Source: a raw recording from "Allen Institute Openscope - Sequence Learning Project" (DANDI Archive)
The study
Head-fixed mice on a running wheel passively watch three 2 s natural movie clips (A, B, C; greyscale footage of mice) while two-photon microscopy images four visual cortical areas at two depths each. Random-order sessions come before and after training on the fixed sequence A-B-C. The project asks whether cortical neurons come to predict a learned sequence, and whether this is common to several areas.

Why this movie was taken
It is one recording of many, not chosen for what it shows, from the start of a random-order session after three training sessions. Awake female mouse 677038, 116 days old, Cux2-CreERT2;Camk2a-tTA;Ai93(TITL-GCaMP6f); lateromedial visual cortex (LM), 169 µm deep. GCaMP6f in upper-layer excitatory neurons brightens when a cell fires. Left: fluorescence, fixed contrast. Right: same field as dF/F against each pixel's median in this clip, black 0% to white +41%, so steady brightness is removed; flickering speckle is noise. 142 frames, 0 to 59.25 s, about 0.42 s apart, each averaging 4 raw frames; smoothed, motion-corrected, borders cropped; 1.15 µm per pixel. Stimuli change every 2 s (A from -1.2 s, C 0.8, B 2.8, grey 4.8, B 6.8, grey 8.8, B 10.8, A 12.8, and so on; grey from 54.9 s). Running averages 1, 5 and 1 cm/s in the 3 s bins from 12 to 21 s, 1 from 24 to 27 s, otherwise about 0.

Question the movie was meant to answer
Which cells, if any, change in brightness, when, and does this relate to the clips, grey screen or running?

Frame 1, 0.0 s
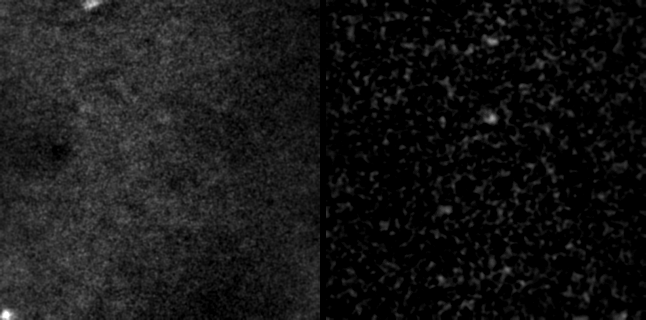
These are layer 2/3 excitatory neurons of LM, a higher visual area that receives much of its input from primary visual cortex. When a neuron fires, calcium enters through voltage-gated channels and binds GCaMP6f, which brightens within tens to hundreds of milliseconds and fades over several hundred more, so each frame blends recent spikes and misses many single ones. In other work, upper-layer firing is sparse and selective, and is modulated by running and arousal. Here the clips come in random order after training on A-B-C, so the experiment can ask whether responses follow the picture, its learned place in the sequence, or the animal's state.

Clip A has been playing for 1.2 s and the mouse is still. Most of the population is quiet: diffuse neuropil glow dominates, and a dark patch is probably the shadow of a blood vessel. Two bright cell-like bodies at the field edges do not stand out in dF/F, so they are near their own median; strong expression or chronically high calcium could explain them. One soma-sized spot does stand out, over a faintly visible cell above the centre, suggesting recent firing. Two weaker spots may be active cells or noise. A single frame cannot link any of them to clip A.

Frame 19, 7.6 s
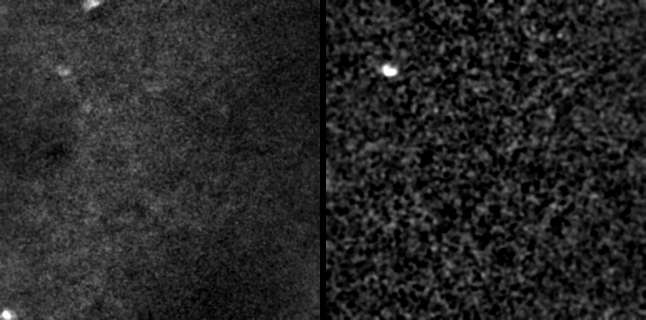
One neuron, up and to the left of the vessel shadow, now looks like a candidate clip B cell. It rises by 0.6 s into the first B, holds until 1.4 s and is back near baseline by 1.8 s; in the second B it is near or above the top of the dF/F scale at 0.8 s. It stays at baseline in A, C and grey, so it probably fires a brief burst to part of the clip. The mouse is still, so running does not explain it. B followed C once and grey once, which favours picture content over learned order, though two repeats could be chance.

Other cells mark other moments. Two near the lower left brighten 0.5 s into C, and one saturates at 0.9 s before fading over about a second. A different lower-left pair brightens only 1.8 s into the first B. Diffuse signal rises 3 to 5% across the field by about 0.5 s into C and B, falls by 1.3 s in C but only by 1.8 s in B, and stays nearly flat in grey. Visually driven neuropil would do this, though arousal remains possible.

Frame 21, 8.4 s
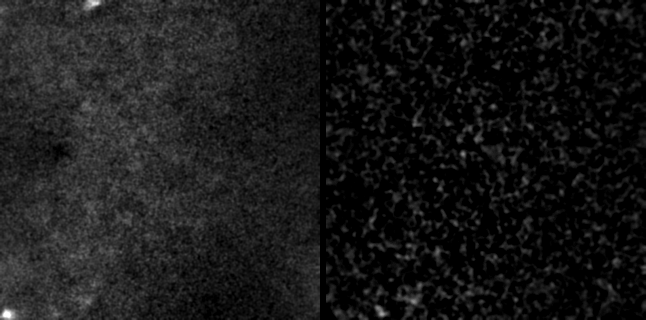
The candidate B cell has stopped firing while clip B is still on the screen. Its dF/F drops from near or above the top of the scale at 0.8 s into the clip to a weak spot at 1.2 s, and is lost in the speckle by 1.6 s. That is about as fast as GCaMP6f fades once calcium is pumped out of the cytoplasm, so few spikes probably followed the burst. This repeats its course in the first B and supports a response to a brief part of the clip rather than to its whole duration, though adaptation or inhibition could also cut firing short.

The diffuse signal falls across the field by 1.6 s, again late in the clip, as expected if visually driven neuropil activity is waning. Against that fall, two weak soma-sized spots appear near the lower left. They sit where the pair brightened late in the first B, about 18 µm or more from the cell that saturated during C, so they are probably late-B neurons answering a second time rather than C cells. The mouse is still, so running is unlikely.

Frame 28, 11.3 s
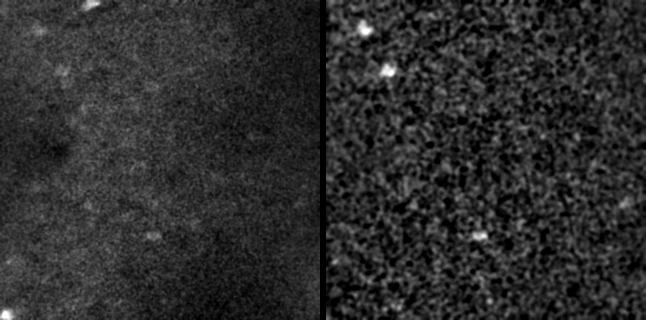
The network goes from near silence in grey to a burst of activity as clip B returns. Diffuse signal is lowest at grey onset, partly recovers during grey, then jumps about 7% across the field by 0.5 s into B, strengthening the case for visually driven neuropil. Grey is not wholly silent: a cell at the top edge stays bright across two frames late in grey, probably firing spontaneously.

Several soma-sized spots appear at about clip onset. By 0.5 s one far above the vessel shadow and slightly to its left, and another in the lower middle, have brightened further, while others have faded. The candidate B cell, directly above the shadow, has newly joined them, in the same place as in the two earlier Bs. The far-upper cell was also weakly active 0.3 s into the second B. This staggered order suggests different cells firing to different moments of the clip. The earliest may have begun before visual input arrived, though frame averaging blurs that timing. The mouse is still, but runs slightly in the next bin, so rising arousal could contribute.

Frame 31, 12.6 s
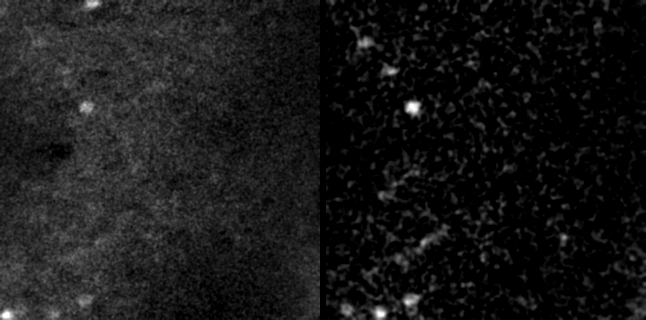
Clip B is driving a relay of brief bursts, with different neurons peaking at different moments. The candidate B cell, directly above the vessel shadow, peaks 1.0 s into B and then fades, its third response in three Bs. A neuron below and to its right also starts by 1.0 s, peaks at 1.4 s and is declining at 1.8 s, so it probably fired longer. Another, below the shadow, is bright in a single frame only.

The longer-firing cell was not evident 1.6 s into the previous B, so B's picture alone may not drive it reliably. It brightened before the slow-running bin began at 12 s, though arousal could have risen earlier.

By 1.8 s diffuse signal collapses while three spots brighten near the lower left. Two of them are the pair seen late in both earlier Bs, so late-B firing is the likeliest reading. A faint line up and to their right is probably a stretch of dendrite lit by calcium entry, made easier to see as the surrounding neuropil dims.

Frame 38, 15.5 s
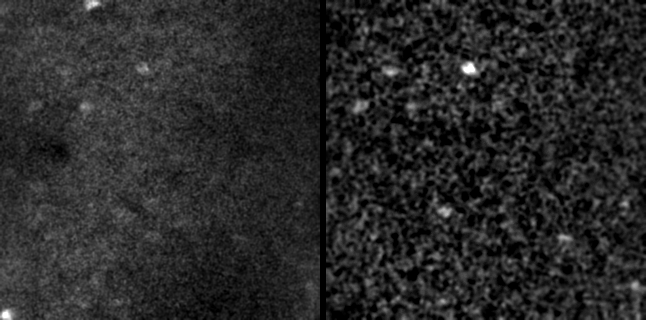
A small group of neurons fires strongly late in clip A. The longer-firing cell from clip B dims by 0.2 s into A, then saturates the dF/F scale at 1.5 and 1.9 s, as does a cell below and to the left of the field's centre. Two neighbours of that second cell flare by 1.9 s. The two saturated cells dim over the next 0.4 to 0.8 s, across the change to B, as expected if firing drops and calcium is cleared. The longer-firing cell is therefore not strictly B-selective. It may respond to something in both clips or follow arousal: the mouse is in a slow-running bin, but these cells fade as the faster bin begins. Another neuron, above the centre, brightens 0.7 s into the new B; it was faintly active 1.0 s into the previous one.

The three late-B spots are gone by 0.2 s into A, as expected when their part of the clip has passed. Diffuse signal rises at 0.2 s into A and falls by 0.6 s, well before B's does, then rises nearly 6% in B. The neuropil's time course therefore seems to depend on the clip, although arousal may add to it here.

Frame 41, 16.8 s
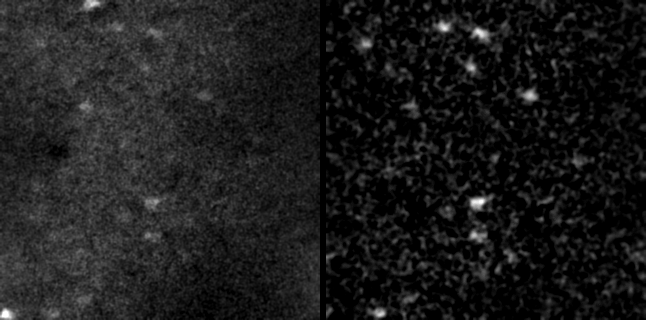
Clip B drives its usual cells again, now with the mouse in its fastest running bin, and activity then passes to a different group. The candidate B cell, above the vessel shadow, is brightest at 1.2 s into B and fades by the clip's end, its fourth response in four Bs. B follows its trained predecessor A for the first time here, with no obviously different response. The neuron above the centre, almost level with it, stays bright for about 0.9 s, so it probably fired repeatedly. By 1.6 s one of the late lower-left cells has brightened at the lower edge, again on schedule. The B relay thus survives running as well as rest.

By 16.8 s, at about the change to A, several other cells brighten together: three toward the top, one to the right of the above-centre neuron, and two just below the centre. The change is too recent to explain them easily. Running-related arousal or the last part of B could; this is the largest number of cells active in any frame so far. Diffuse signal falls from 1.2 s into B, as in earlier Bs, so the switch is probably neural.

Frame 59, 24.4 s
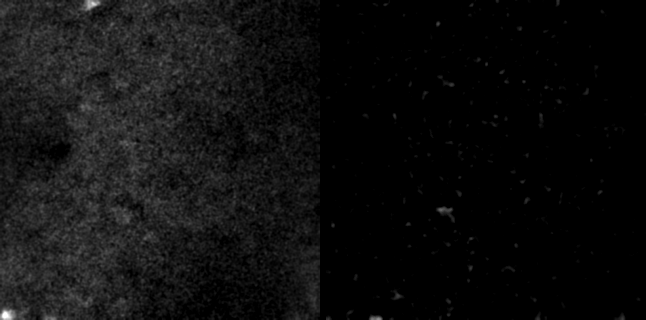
One neuron below and to the left of the field's centre takes over as the most persistently active cell, the one that saturated late in the earlier A. It is faint until 17.2 s, jumps above the dF/F scale by 17.6 s, stays bright at 20.6 s and is almost gone by 21.9 s. That outlasts the decay of one burst and spans two A clips into C, so repeated firing is likely. Its firing since 13.4 s falls almost wholly within the running bins, so arousal could sustain it, though it does not simply follow speed.

The population is also busiest around running: about three cells are active per frame from 12 to 21 s, against about one before and after. Excitatory cells in V1 likewise fire more during running when a stimulus is shown (PMC5030095), but this is one episode with no grey in it, so the cause is unproven.

The group seen at 16.8 s largely disperses. One member, below the centre, brightens again from 22.7 to 23.1 s, across the change from C to A, with the mouse still. By 24.4 s the population is nearly silent. Diffuse signal is lowest at 20.6 and 24.4 s, late in two A clips, where it sinks 4 to 6% below its median.

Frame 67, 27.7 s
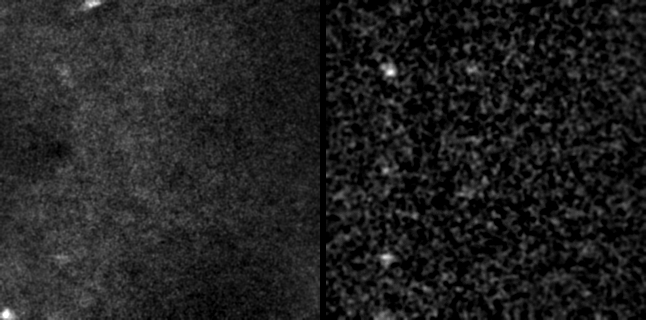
The population comes out of its quiet spell in two steps. Diffuse signal climbs back to baseline within about 0.5 s of grey beginning at 24.8 s, as expected if clip A had been holding it down and grey releases it. The cell that fired persistently earlier drops into the noise. A neuron at the left edge brightens from 26.1 s, late in grey, and another near the right edge by 26.5 s; both are brightest at about the change to B and are lost by 27.7 s. That fits brief firing, probably spontaneous, followed by calcium clearance. Running averages 1 cm/s from 24 to 27 s, as in two of the busier bins before, yet few cells fire, so slight running alone is not enough.

B begins at 26.8 s and its relay restarts. The far-upper cell is active by 0.5 s, when the candidate B cell appears faintly, and the candidate is brighter at 0.9 s. A lower-left neuron joins them at 0.9 s. Diffuse signal rises 3 to 4% by 0.5 s and stays up, as in earlier Bs. With running near zero by then, this is more support for visually driven neuropil.

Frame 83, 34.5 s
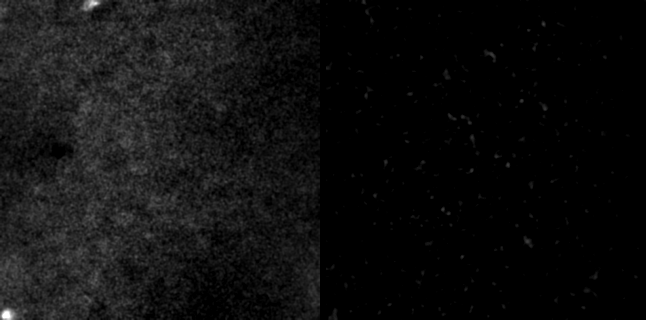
Clip B finishes its relay and the population falls back toward silence. The candidate B cell is strongest 1.4 s into B, when a neuron in the upper right flares with it, and the two late lower-left cells brighten at 1.8 s as both fade. All are gone by 29.0 s, at about grey onset, as expected once firing stops and calcium is cleared.

Through grey the diffuse signal stays nearly flat while single cells fire: one at the lower edge from 29.4 s, and one above and left of the centre, clearest at 30.3 s. With no clip and no running, this is probably spontaneous, or a preference for grey. At 31.1 s, 0.2 s into C, one neuron near the top and one near the lower left brighten in both views and are lost by 32.4 s. The lower-left one sits where a cell fired 0.5 s into the first C, so it may be an early-C cell.

Diffuse signal rises about 3% in C and is falling by 1.5 s. It barely rises in A and drops 6% below its median by 34.5 s. The mouse is still, so running cannot explain these swings; the clip fits better.

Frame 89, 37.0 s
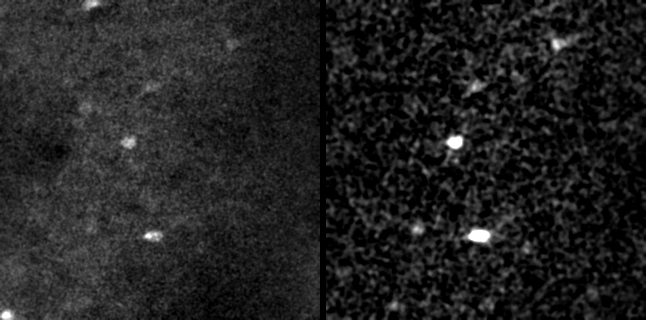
Neurons fire one after another through clip C, then several fire together as it ends. After C begins at 34.9 s, a lower-left cell saturates dF/F at 0.4 s, weakens by 0.8 s and is lost by 1.2 s, when a cell in the upper right flares and then fades within about 0.4 s. Each decline fits a short burst followed by calcium clearance. The lower-left cell was also active early in two earlier Cs, so it is probably responding to C's opening.

By 37.0 s, 0.1 s after the change to A, two neurons saturate, one just left of the field's centre and one below it, with weaker cells nearby and farther up. A shared drive by A's onset is possible, but the last part of C, or its ending, fits better. The cell below the centre also fired as earlier Cs ended, at 22.7 and 32.8 s, while three of the four earlier A onsets that did not follow C left it quiet. A weaker neighbour was already rising at 36.6 s.

Diffuse signal recovers from A's trough, peaks 0.4 s into C, falls by 1.2 s and rises again as A starts. With the mouse still, this supports visually driven neuropil.

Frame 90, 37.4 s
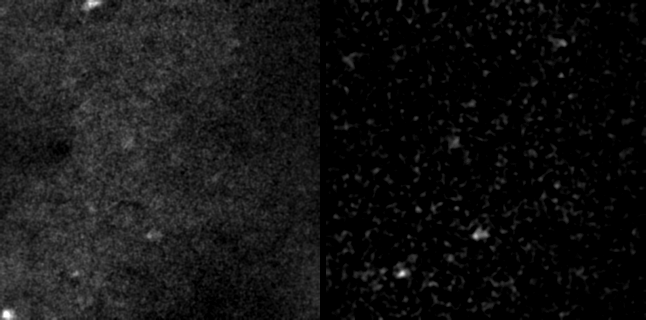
The synchronous burst ends almost as quickly as it began. The two saturated neurons, left of the field's centre and below it, drop within about 0.4 s to a faint trace and a weak spot, and both also dim in raw fluorescence. That residue is what GCaMP6f should leave as calcium is cleared after a short burst, so few spikes probably followed. Of the weaker companions, the upper-right cell lingers faintly. One lower-left neuron moves the other way, brightening in both views against the general fall, so it probably fired as the others stopped.

Diffuse signal collapses by 0.5 s into this presentation, much earlier than in the preceding C. The clip is A, and its two previous presentations, at 22.8 and 32.9 s, also fell below the median by 0.7 s. So the fall looks like part of the response to A rather than a return to grey: the clip probably gives this patch of LM little excitation after its opening, or recruits inhibition. The burst itself ended with C's last moments behind it. The mouse is still, so running does not explain it.

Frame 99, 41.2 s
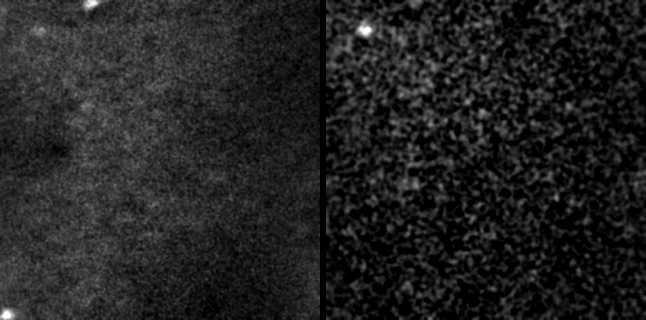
The population stays almost silent through the rest of clip A, then revives in grey and again in B. The last active cells, including the lower-left neuron, are gone by 37.8 s, as expected once firing stops and calcium is cleared. No soma stands out at 38.7 s, and diffuse signal sinks to 4 to 5% below its median. A thus quiets this patch more than grey does.

When grey begins at 38.9 s, diffuse signal rebounds to slightly above the median at once and then drifts near it, as if released from A. Somatic firing in grey stays sparse: the early-C cell is weakly active just after grey onset, and faint cells appear in the upper field at 40.3 and 40.8 s. Diffuse signal then rises most strongly 0.3 s into B, especially toward the upper left, as visually driven neuropil should. Running averages about zero, though arousal could add to it.

By 41.2 s, 0.3 s into B, the neuron far above and slightly left of the vessel shadow saturates dF/F and emerges in raw fluorescence. It is the cell that fired early in four previous Bs, so it is probably answering the clip's opening again.

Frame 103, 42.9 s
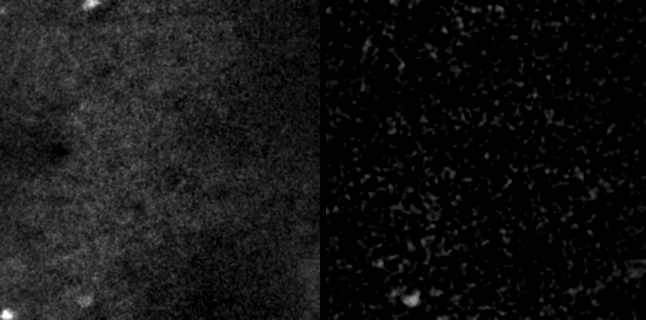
LM neurons run through the clip B relay again, in the same order and at similar times as before, with the mouse still. The far-upper neuron fades by 0.7 s into this B, just as the candidate B cell, directly above the vessel shadow, saturates dF/F. The candidate weakens by 1.1 s and is lost by 1.5 s, consistent with a brief burst followed by calcium clearance. It has now responded to all six Bs, after A, C and grey, which favours picture content over a place in the sequence.

A neuron in the upper right flares at 1.1 s, where one fired 1.4 s into the previous B. Adjacent lower-left cells then brighten at 1.5 s in both views. The right-hand one, which persists to 42.9 s, is one of the late-B pair; its companion of earlier Bs is not evident this time. So membership of the relay varies from trial to trial while its order holds.

Diffuse signal stays raised until 1.1 s and is back to baseline by 1.5 s, as waning visual drive would predict. In V1, neuropil answers visual stimuli more reliably than nearby cells do (PMC5519560), and the same seems true here.

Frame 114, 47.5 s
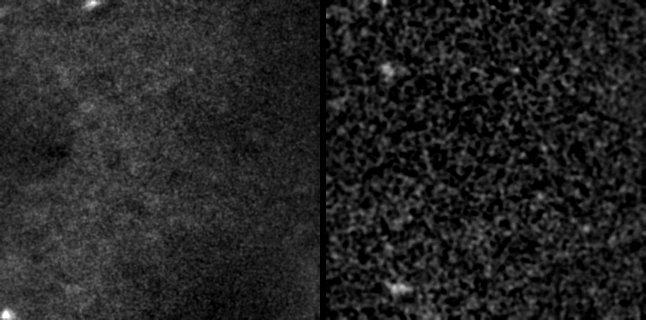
The population stays sparse through grey and A, then revives early in the next B. The late-B neuron goes quiet and its calcium clears by 43.7 s. Single cells follow: one in the upper right at 44.5 s, late in grey, and one near the upper-left edge at 45.4 s, 0.5 s into A. Both fade by the next frame or two, consistent with short bursts; the first needs no clip to drive it.

By 47.5 s, 0.6 s into B, the candidate B cell above the vessel shadow is active again, more weakly than before, for its seventh B in seven. A lower-left neuron fires with it. That cell sits where one of the adjacent lower-left cells fired late in the previous B, not where the companion at 27.7 s was, so this pairing is not a fixed one.

Diffuse signal creeps back to baseline in grey, rises briefly as A starts, sinks 4% below its median late in A, then rises field-wide in B. Each of these courses repeats what the same stimulus did earlier, so visually driven neuropil explains both the recovery in grey and the fall in A. Running averages about zero.

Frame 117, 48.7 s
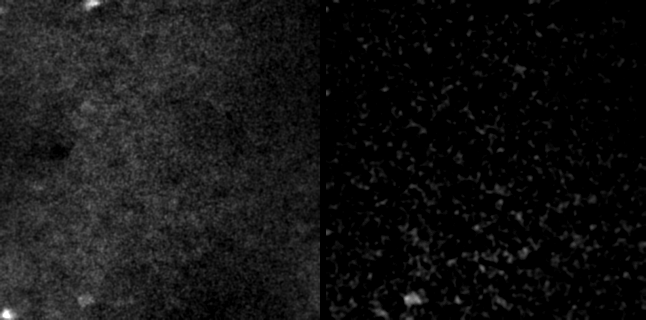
The population repeats the B clip's handover, more weakly than before. The candidate B cell above the vessel shadow weakens by 1.0 s into the presentation and is lost by 1.4 s. Its lower-left partner drops out by 1.0 s. Both declines fit short bursts followed by calcium clearance. The far-upper early cell was not clear this time, so single cells skip some repeats. B follows its trained predecessor A here, as it did once before, and the candidate responds no more strongly than after grey.

By 1.4 s a different lower-left neuron, just below and to the right of that partner, begins to brighten. It strengthens at 1.8 s in both dF/F and raw fluorescence, so it probably keeps firing as the others fall silent. It is one of the pair that brightens late in earlier Bs, at the same place and time, and without running.

Diffuse signal stays raised until 1.0 s, slips by 1.4 s and collapses by 1.8 s. This is B's usual course, and the fall leaves the late cell standing out against a darker background.

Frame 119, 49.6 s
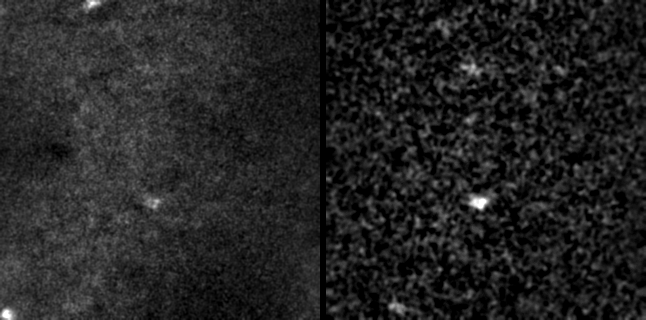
LM hands activity to a new set of neurons as B gives way to C at 48.9 s. The late-B neuron is no longer distinct in dF/F 0.3 s into C, as expected if it stopped firing near the end of B and its calcium was cleared, although rising background may hide a remnant. Two other lower-field cells are active by then, but both are lost by 0.7 s, consistent with short bursts.

By 0.7 s, a neuron below and slightly left of the field's centre has jumped from background to near or above the top of the dF/F scale, and it stands out in raw fluorescence, so a new burst is likely. It lies about 40 µm from the cell that fired persistently from 18 to 21 s, so it is a different neuron, and it was weakly active 0.6 s into an earlier C. The candidate B cell shows no response, as in every C before.

Diffuse signal rises field-wide by 0.3 s and peaks at 0.7 s, C's usual course, consistent with visually driven neuropil. The mouse is still.

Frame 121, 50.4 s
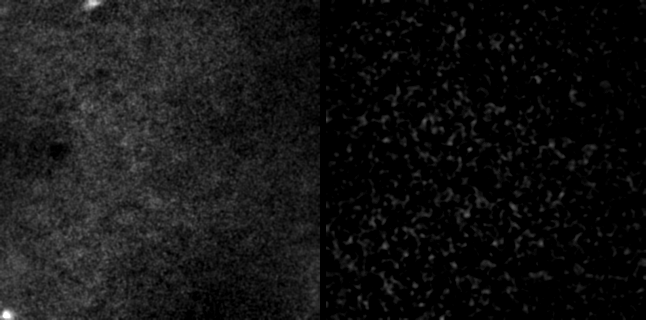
The population falls back toward silence while clip C continues, with one last brief burst on the way. The neuron below and slightly left of the field's centre drops from the top of the dF/F scale to a faint residue by 1.1 s into C and is lost by 1.5 s, dimming in raw fluorescence too. That fits one short burst followed by calcium clearance. The weaker upper and lower-edge spots also vanish by 1.1 s.

One upper-right neuron is bright only at 1.1 s. It is the same cell that flared 1.2 s into C at 36.1 s, and it stays at baseline in A and B, so it is probably tuned to a moment of C, although it missed the three Cs before those. The other upper-right cell, seen in B at 42.0 s, lies about 45 µm away and is a different neuron.

Diffuse signal falls in two steps, dropping by 1.1 s and below baseline by 1.5 s. That is earlier than in B and repeats its course in previous Cs, so waning visual drive explains it without running.

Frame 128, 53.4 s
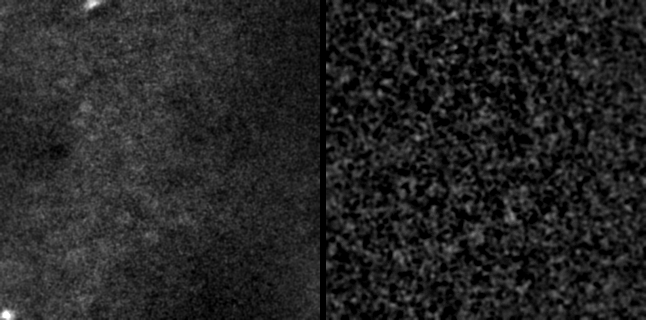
LM neurons twice fire in small groups as a clip C comes to its end, and diffuse activity rises only after the cells have dimmed. At 50.8 s, as one C gives way to another, neurons below-left of the field's centre and just above-left of it jump to near the top of the dF/F scale, with weaker cells above and below. Two of the lower ones also fired as C ended at 37.0 s, when the next clip was A. All but a trace is lost by 0.4 s into the new C, consistent with short bursts and calcium clearance, as diffuse signal rises field-wide.

The second group builds more gradually. Two neurons to the right of the vessel shadow emerge at 52.5 s, 1.6 s into C, and the left one intensifies by 52.9 s, at the change to B. Both have faded by 53.4 s, when B's diffuse rise begins. This early start argues against onset drive. The last part of C is the likeliest cause, since it is what the three groups share; an offset response or anticipation of the next change is possible. The mouse is still.

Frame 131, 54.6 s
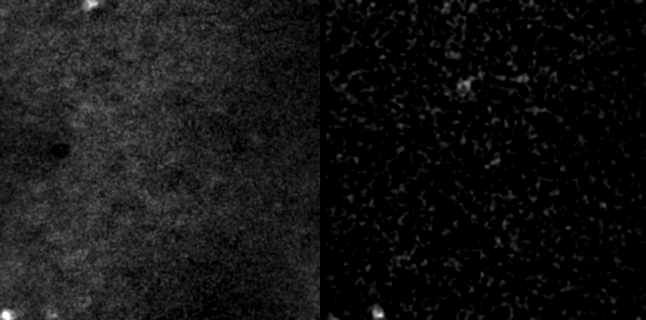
Clip B drives its usual diffuse rise but recruits few of its usual neurons. Diffuse signal is up 4 to 5% at 0.5 to 0.9 s, slips by 1.3 s and collapses across the field by 1.7 s, as in every earlier B. Grey begins only at 54.9 s, so it cannot have caused this fall; waning visual drive fits, and running averages about zero.

The candidate B cell shows no response around 1.0 s, its first miss in eight Bs, and the far-upper early cell is silent too. So the input reaching the neuropil was much the same, while these cells stayed below threshold or failed to fire. Variable firing to a repeated picture is common in upper-layer cortex, and adaptation or lower arousal could add to it.

One lower-left neuron flares at 54.2 s in both views and is lost from dF/F by 54.6 s, as expected after a short burst and calcium clearance. By then another, at the lower edge, has brightened in both views, at or beside the left-hand late-B cell. A weaker cell above the centre also appears, in dF/F alone.

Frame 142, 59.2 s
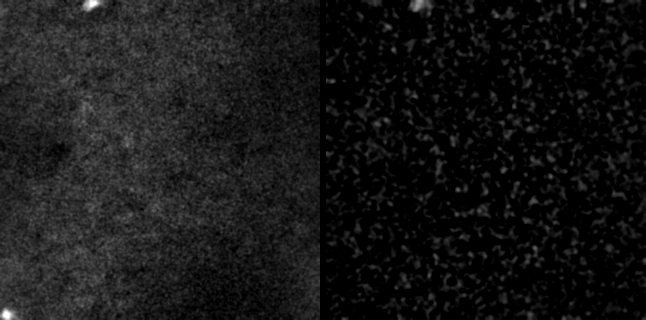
One neuron fires an exceptionally strong burst in grey while its neighbours stay quiet. The persistently bright cell at the top edge already saturates dF/F at 55.9 s, 1.0 s into grey, and at 56.3 s its dendrites light up, probably because action potentials spread back into them and opened calcium channels. The dendrites are dark again by 56.7 s, while the soma stays saturated at 57.6 s, is dimmer at 58.4 s and faint by 59.2 s. Thin branches have more membrane per volume, so they should clear calcium faster; the slow somatic decay suggests a large calcium load or continued firing. The cell's steady brightness hid a neuron that can still respond, though overexpression may distort its calcium handling.

With no clip or running, the burst is probably spontaneous. It stays in one cell, unlike the widespread interictal-like events seen in one of seven mice of this genotype (PMC5604087). A cell above the vessel shadow and to its right is weakly active at 58.0 s, as it was in the grey at 30.3 s, and another below the centre fires at 58.4 and 58.8 s. Diffuse signal returns from B's trough to within about 1.5% of its median and stays nearly flat across three grey periods, without a clip-like peak.

